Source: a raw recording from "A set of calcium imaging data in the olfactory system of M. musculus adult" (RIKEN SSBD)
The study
In vivo two-photon GCaMP imaging of the adult mouse olfactory system (sensory neuron cell bodies, their axon terminals in glomeruli, and mitral/tufted cells), comparing activity during nasal airflow and during odors at several dilutions.

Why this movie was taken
It is one trial of many, not chosen for what it shows. A living, tracheotomized mouse receives artificial sniffing (one cycle per 0.6 s, inferred) and valeraldehyde 1:100 (inferred from the label) for 12 s. Onset at about 55 s is inferred, not recorded. GCaMP3 reports calcium in mitral/tufted cells, probably their dendrites in glomeruli (inferred). Both panels show the same 290 x 24 µm strip. Top: fluorescence (gray). Bottom: dF/F against the mean of 48-53 s; black no change, red +30%, yellow +80%, white +150% or more, blue -25%, cyan -50%. Frames are 0.111 s apart, each the mean of 3 scans, covering 48.0-75.8 s of an 81 s recording. The dF/F is blurred (4 µm); detector offset, motion and bleaching are uncorrected. No structures are labelled.

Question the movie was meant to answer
Does mitral/tufted cell calcium change around the odor period, and if so where, when and in which direction, and does it vary with the sniff cycle?

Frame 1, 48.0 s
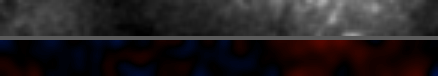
Mitral and tufted cells, the output neurons of the olfactory bulb, are being read here through GCaMP3, probably in the dendritic tufts they send into glomeruli. In the mouse, each glomerulus gathers axons from sensory neurons sharing one odorant receptor. Those axons release glutamate onto the tufts, while periglomerular and other local interneurons feed back inhibition, so an odor can either raise or lower tuft calcium. Sensory neurons also respond to the mechanical force of airflow, so artificial sniffing alone can drive the circuit rhythmically. Valeraldehyde, due at about 55 s, will test whether odor adds to, suppresses or reshapes that airflow-driven activity.

For now the cells are in their pre-odor state. One stretch of neuropil has high resting fluorescence with brighter, process-like streaks, perhaps one glomerulus or parts of several, and the dimmer tissue beside it may be another glomerulus or the space between. The bright stretch sits modestly above its own 48-53 s mean, while the dim tissue shows only a weak patchwork of rises and dips, as expected from noise on low signal. The coherent rise could be sniff-driven calcium, spontaneous activity, slight tissue motion or early bleaching; one frame cannot separate these, but recurrence every 0.6 s would favour sniffing.

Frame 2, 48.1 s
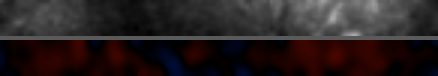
The mitral/tufted tufts are still in their airflow-only state, with no clear new event. The brightest neuropil stays modestly above its 48-53 s mean for a second frame, over much the same territory. Independent detector noise would be unlikely to repeat this way, so the elevation is probably either calcium shared by many processes or a slower drift from motion or bleaching. GCaMP3 typically takes hundreds of milliseconds to decay, so calcium left from a single sniff could easily span this 0.11 s.

In the dim middle tissue, the small rises and dips have rearranged, as expected if they are mostly noise. The moderately fluorescent neuropil at the far end, perhaps a second glomerulus, shifts from about baseline or just below to slightly above it. If sniffing is exciting both regions, they should rise and fall together every 0.6 s; one step this small could still be flicker or a slight focus shift.

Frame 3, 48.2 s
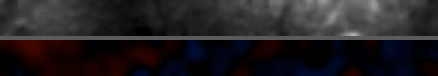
The elevated signal in the brightest tuft neuropil has gone: within 0.11 s it falls from modestly above its 48-53 s mean to about baseline, with patches slightly below. Bleaching is too slow to explain a drop this abrupt, so that earlier suggestion now looks unlikely for most of the rise. If it was calcium, the tufts may be between sniff-driven inputs, with pumps and exchangers clearing what entered. GCaMP3 usually releases calcium over hundreds of milliseconds, however, so such a rapid, nearly complete fall is also compatible with a small focus shift or frame-to-frame noise.

The moderately fluorescent neuropil at the far end remains weakly elevated, so the two regions are not moving together here. Separate glomeruli can follow airflow with different strengths and phases, but changes this small cannot show that they do. A return of the rise near 48.6-48.7 s would favour sniffing.

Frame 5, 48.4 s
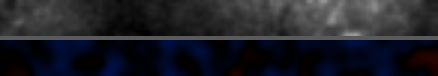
Tuft calcium may be settling into a low phase between sniff-driven inputs. The brightest neuropil dips coherently below its 48-53 s mean at 48.3 s and stays weakly below it at 48.4 s. The far-end neuropil loses its elevation about one frame later, so most of the strip is now slightly low. This need not mean inhibition: the reference mean averages over several sniffs, so calcium that merely decays between inputs would fall below it.

Small tissue movement is a serious alternative. The streak-like process in the bright neuropil blurs at 48.3 s, when that region's dip is deepest, and sharpens again at 48.4 s, as if the tissue briefly shifted. The dim tissue is also mostly low now, which suits a shared optical cause at least as well as glomerulus-specific signalling. The lag between the two regions is a single frame of small changes, too little to establish different sniff phases.

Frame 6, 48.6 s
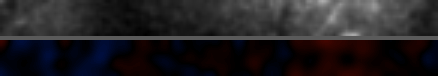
Calcium is probably rising again in the tufts of the brightest neuropil, as a new airflow-driven input would produce. That region swings from weakly below its 48-53 s mean to modestly above it in one 0.11 s step, about 0.56 s after it was first seen elevated. This fits the recurrence predicted from the 0.6 s sniff cycle, though one repeat cannot establish a rhythm. If sniffing is responsible, sensory axons mechanically excited by airflow would be releasing glutamate onto these tufts.

The far-end neuropil stays mostly weakly low, so the rise is not a change in brightness shared by the whole strip. The two regions may belong to glomeruli with different airflow sensitivity or sniff phase. Movement remains possible: the streak-like process looks slightly sharper and brighter, and refocusing could favour one region. But it had already sharpened at 48.4 s while its surroundings stayed low, so focus alone explains the sequence less well. The dim middle tissue changes only in patches, at noise level.

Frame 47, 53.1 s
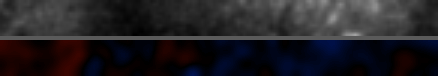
The mitral/tufted tufts keep following the artificial sniffs through these 4.5 s. Averaged over the cycles since 48 s, calcium signal in the brightest neuropil swings about 3% above and below its mean every 0.6 s, and the far-end neuropil swings about 2%. Single cycles are hard to tell from noise, but the repeated rhythm is at least twice what the same values give in shuffled order. Airflow alone therefore probably drives glutamate release onto both sets of tufts. In other work, olfactory sensory axons and bulb output neurons also lock to sniffing without odor, at least partly through mechanosensation [PMC7378796].

The far-end swing peaks about 0.14 s after the bright one. The latest cycle shows it: the bright region is high at 52.9-53.0 s and low at 53.1 s, just as the far end becomes slightly high. Two glomeruli with different input timing or local inhibition would do this. Airflow-locked movement in depth could contribute and cannot be excluded.

Neither region develops a sustained rise or fall, so bleaching and slow drift are minor so far, leaving a fairly stable baseline for judging valeraldehyde.

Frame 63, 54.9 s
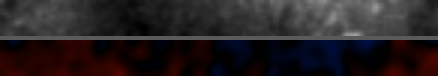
The tufts' small swings remain locked to the sniff cycle just before valeraldehyde is due. The brightest neuropil is low at 54.3-54.4 s, near baseline at 54.5 s, modestly high at 54.6-54.8 s and back at or just below baseline at 54.9 s. Its highs at about 48.1, 48.6, 53.0 and 54.7 s fall close to whole multiples of 0.6 s apart. The far-end neuropil is high at 54.3 s, low by 54.5 s and high again at 54.8-54.9 s, repeating its lag of about 0.15 s.

Mechanically excited sensory axons could drive two glomeruli at different phases. Sideways tissue movement is a poor explanation: the strip shifts by only about 0.1 µm with each sniff, and the swings are not concentrated at the edges of bright structures, where a shift would show most. Movement in depth is harder to exclude, because the streak-like process is crisper at 54.6 s than at 54.3 s, although a dendrite that gains more calcium than its surroundings would also stand out more. Neither region shows a sustained change that would indicate odor.

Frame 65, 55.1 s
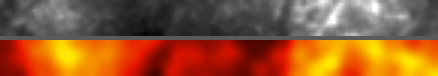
Mitral/tufted tufts in both glomerulus-like regions are now strongly excited, in time with valeraldehyde's inferred arrival. Odor-activated sensory axons are probably releasing glutamate onto them, and calcium is entering through glutamate receptors and voltage-gated channels. The far-end neuropil leads: at 55.0 s it averages about +30%, and over +40% in its core, while the brightest neuropil is near +17%. The dim processes at the bright region's outer edge start just as early, also near +30%. By 55.1 s both regions stand at about +50-60%, far above every earlier swing.

The far-end region lagged during airflow alone but leads here, so its delay is not fixed. The same early start occurs in three repeat trials, so it is not a chance of single-frame noise. Receptor sensitivity, or how quickly odor reaches each set of sensory neurons, could set the new order. In the bright region, streak-like processes and puncta gain most fluorescence, as expected if calcium rises inside individual dendrites, though sharper focus may add some. The middle tissue rises to only about +20%, from sparse dendrites or out-of-focus light. Whether this is one sniff's response or a sustained one is still open.

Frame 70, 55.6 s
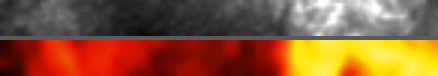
The tufts in the brightest neuropil are staying excited through a full sniff cycle and then receiving another push, while the far-end tufts first lose over half of their response and then turn upward. In the bright region, calcium signal climbs to about +80-85% at 55.2-55.3 s, eases to roughly +55-60% at 55.4-55.5 s, then returns to its earlier peak at 55.6 s. That rebound, about 0.6 s after the odor rise began, suggests each sniff delivers fresh odor-driven glutamate before the previous calcium and GCaMP3 signal has cleared. The fall at 55.4 s, about a quarter in one frame, is well within what GCaMP3 can follow: its half-decay is about 0.13 s in purified protein, judged from a variant 40 times faster [PMC4630588]. Movement is not needed to explain it.

The far-end neuropil declines over about 0.4 s from +50% to near +20%, then climbs back to about +28% at 55.6 s. It has begun a second response, but whether that will match the first is still open; its input may be adapting, or local interneurons may be inhibiting it.

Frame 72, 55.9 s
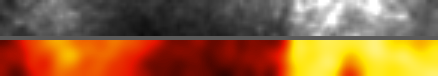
The far-end tufts are completing a second response, about one sniff after their first. Their calcium signal climbs from about +28% at 55.6 s to +41-43% at 55.8-55.9 s, somewhat below the first peak of about +50%. Fresh odor probably reaches the receptors with each sniff and renews glutamate release before the earlier calcium signal has fully decayed; the smaller second peak leaves room for early adaptation or inhibition.

The brightest neuropil rises to around +100% at 55.8 s, its highest yet, and begins to ease at 55.9 s, so the far-end region is again slightly later, as during airflow alone; its lead at odor onset may have been specific to the first exposure.

Strong excitation stops abruptly at the edge of the bright neuropil, as expected at a glomerular border, while the middle tissue stays near +15%. Inside it, one small patch at the strip's edge rises only about half as much. That patch was among the brightest structures before odor, which rules against a blood vessel there and suggests a strongly labelled or autofluorescent body that this odor excites weakly.

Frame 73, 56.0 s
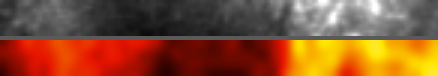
Both groups of tufts are now easing between odor-driven inputs, as calcium is pumped out faster than it enters. From 55.9 to 56.0 s the brightest neuropil slips from about +90-100% to +65-85%, and the far-end neuropil from +40-60% to roughly +30-40%. Losing about a fifth to a third of the response in 0.11 s is plausible for GCaMP3 decay. The timing also fits the sniff cycle, since the bright region eased similarly at 55.4-55.5 s, about 0.6 s ago.

Both regions stay well above baseline, so the next sniff would probably add to calcium that has not cleared. The far-end region began falling only a frame after the bright one, so its lag in this cycle is short.

The middle tissue dims too, to about +5-15%. Scattered light from its neighbours could explain that, but a shared focus shift may also contribute. The bright region's sharp border and its weaker patch persist, as expected if they reflect anatomy.

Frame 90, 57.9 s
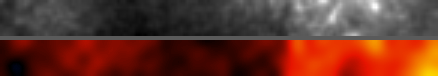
Sniff-locked odor excitation of the mitral/tufted tufts continues, but in both regions the response is smaller than at first. The bright neuropil's peaks step down sniff by sniff, from about +98% at 55.8 s to +85%, +77% and, in the latest cycle, +66% at 57.5 s; between sniffs it eases to about +35-37%. The far-end tufts adapt sooner: their peaks fall from about +43% to +32%, then settle near +28% from 57.0 s. Between inputs they drop to about +10%, still above baseline.

Receptor adaptation, weaker glutamate release or growing local inhibition could each reduce the drive, as could a falling odor concentration, though fading odor alone would not readily let one region level off while the other keeps declining. The bright region's raised floor suggests stronger or longer-lasting input there, or slower clearance. At its outer edge, dimmer processes stay near +55-75% while their neighbours fall to +36%, with a swing about as large, so they seem to carry an extra sustained component, perhaps from more prolonged calcium entry. The streak-like process does not become crisper at this cycle's peak, so the swing does not look like refocusing.

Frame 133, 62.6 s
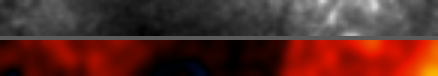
Valeraldehyde still drives the mitral/tufted tufts on every sniff, but about 7.5 s into the odor the bright region's response has weakened further. In the latest cycle the brightest neuropil bottoms out near +20% at 62.2 s, jumps to about +40% one frame later, peaks near +45% at 62.4 s and eases to roughly +25% by 62.6 s. Around 57.5 s it swung between about +37% and +66%, so its floor has fallen while much of each swing survives. Less calcium is probably carried over between sniffs, as expected if receptors adapt, axons release less glutamate or inhibition grows. After longer odor exposure in other mice, habituation of this layer was traced mainly to the sensory neurons [PMC4585128].

The far-end tufts still peak near +20-25%, little below their level at 57.6 s, so bleaching or fading odor shared by the strip is not the main cause. Their lag behind the bright region averages only about 0.04 s over these cycles, too short to see in a single one. The bright region's outer processes remain strongest, swinging between about +31% and +61%. That swing is at least as large as their neighbours', so a sustained component is likelier than slow clearance. The middle tissue is nearly at baseline.

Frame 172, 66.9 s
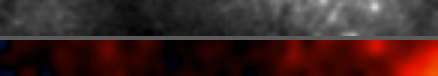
Near the end of the inferred 12 s of valeraldehyde, each sniff still excites the mitral/tufted tufts, and their adaptation appears to be levelling off. The brightest neuropil peaks at about +38-43% through most of these cycles and +36% at 66.6 s, only modestly below the +45% of about 4 s earlier. The far-end tufts still reach roughly +20-23% on every sniff, so a loss shared by both regions, from bleaching or fading odor, is not obvious. Sensory input and local inhibition may be approaching a balance in which each sniff still triggers glutamate release.

The two regions peak almost together, the far end trailing by about 0.05 s on average instead of the 0.15 s seen with airflow alone. The outer processes crest in the same frame as their neighbours, at about +53%, and still average near +29% at 66.9 s, again more like an added sustained input than a slow or late response.

By 66.9 s most of the bright region has dropped to about +12%, slightly below its usual floor of +13-18%, and the far-end tufts are near +5%, their usual low. Only the next sniff can show whether odor drive is ending.

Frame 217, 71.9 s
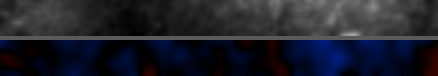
The mitral/tufted tufts stop responding to valeraldehyde, and both regions then fall below their pre-odor calcium level. The sniff due at about 67.1 s brings no new rise; the signal decays over a few tenths of a second and crosses baseline by 67.3 s. From 67.6 to 69 s the bright region averages about -7%, and -11% along its streak-like process, and the far-end tufts about -6%. In both, the 0.6 s rhythm sinks below detection, although airflow presumably continues. The far-end tufts then recover, reaching baseline by about 70.5 s with their sniff-locked swings restored to about 2%, seen at 71.5-71.7 s. The bright region stays near -6% with only a faint rhythm, under 1%.

Losing the airflow response together with the resting level suggests that adapted sensory axons briefly release less glutamate. In other mice, suppressed mitral/tufted calcium nearly always came with reduced glutamate input rather than inhibition alone [PMC8059884]. Lingering inhibition or after-hyperpolarization remain possible. Bleaching would not reverse in the far end, and the tissue's sideways drift of about half a micrometre is too small to cause the bright region's fall; focus drift is less easily excluded. The outer processes alone stay slightly high, at about +3%.

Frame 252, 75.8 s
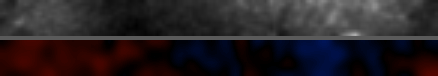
The mitral/tufted tufts are returning to airflow-driven activity, but the brightest neuropil has not fully recovered from its post-odor depression. Its mean creeps up from about -6% at 72-73 s to -3% after 75 s, and its sniff rhythm is back at about 1.5%, roughly half its pre-odor size. In the last cycles it lies near -5 to -6% at 75.2-75.4 s, comes nearly to baseline at 75.7 s and dips again. That crest falls about 35 sniff cycles after the one near 54.7 s, so the beat continues through the depression. Level and rhythm recover together, as expected if sensory axons are slowly regaining their glutamate release; lingering inhibition or after-hyperpolarization could also hold both down, and slow focus drift may lower the level.

The far-end tufts stay at or just above baseline with swings of nearly their pre-odor size, again trailing the bright region, by about 0.2 s averaged over these cycles. The long lag of airflow alone has therefore returned now that odor is gone. Over this trial, tuft calcium rose sniff by sniff with odor, adapted, and then undershot in both regions, briefly at the far end and for at least 8 s in the bright one.

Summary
In the olfactory bulb, sensory axons sharing one receptor release glutamate onto mitral/tufted tufts within a glomerulus, and local interneurons restrain them. GCaMP3 reports the resulting calcium, probably in two glomerulus-like regions here.

From 48.0 to 54.9 s, airflow alone accompanied small but regular 0.6 s swings, about 3% in the brightest neuropil and 2% in the far-end tufts, which peaked about 0.15 s later. At about 55.0 s both regions were excited, the far-end tufts and the bright region's outer edge leading by about a frame. The brightest neuropil reached about +100% and the far-end tufts about +50%, with renewed rises every sniff, as if each delivered fresh odor before earlier calcium cleared. Far-end peaks settled near +28% within about 2 s, while the bright region's declined for longer, to about +36% by 66.6 s, consistent with adaptation. No rise followed the sniff due near 67.1 s. From about 67.5 to 69 s both regions lay 6-7% below baseline and their sniff rhythm vanished. The far-end tufts recovered by about 70.5 s; the bright region was still low at 75.8 s.

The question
The movie largely answers it. Calcium rises at about 55.0 s in both regions, most in the bright neuropil, and stays raised for about 12 s. Three repeat trials show the same course. Odor onset is inferred, and without an odor-free trial the cause is not proven.

Variation with sniffing is clear during odor and, averaged over cycles, before it; all four trials show both. Sideways movement locked to sniffing is only about 0.1 µm, and the pre-odor swings are largest where the odor response is largest, so calcium is the likelier source; movement in depth was not measured. A later decrease occurs in both regions, brief at the far end and lasting in the bright one, in every trial. Cell identity is inferred.

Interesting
First, after odor the tufts lose both their resting level and their airflow response, and recover at different speeds in the two regions. Adapted sensory axons releasing less glutamate would explain both; elsewhere, suppressed mitral/tufted calcium nearly always came with reduced glutamate [PMC8059884]. Lasting inhibition or after-hyperpolarization could contribute. Confidence is high for the undershoot, low to moderate for its cause. Glutamate imaging on the same tufts, then local GABA-receptor block, would test it.

Second, the far-end tufts lag by about 0.15 s with airflow alone, lead at odor onset, trail by only about 0.04 s during odor, and lag by about 0.2 s again afterwards. Odor may retime glomeruli through receptor kinetics or inhibition. Confidence is moderate to high for the timing, since the repeats agree, but low for the mechanism. Faster imaging with a recorded sniff trace and varied concentrations would test it.

Third, the bright region's outer processes sit higher between sniffs (57.9 s) but swing about as much, and do not undershoot. They could be another cell type, such as tufted rather than mitral, or a neighbouring glomerulus. Confidence is moderate for the difference, low for its cause. Sparse cell-type-specific labelling would test it.

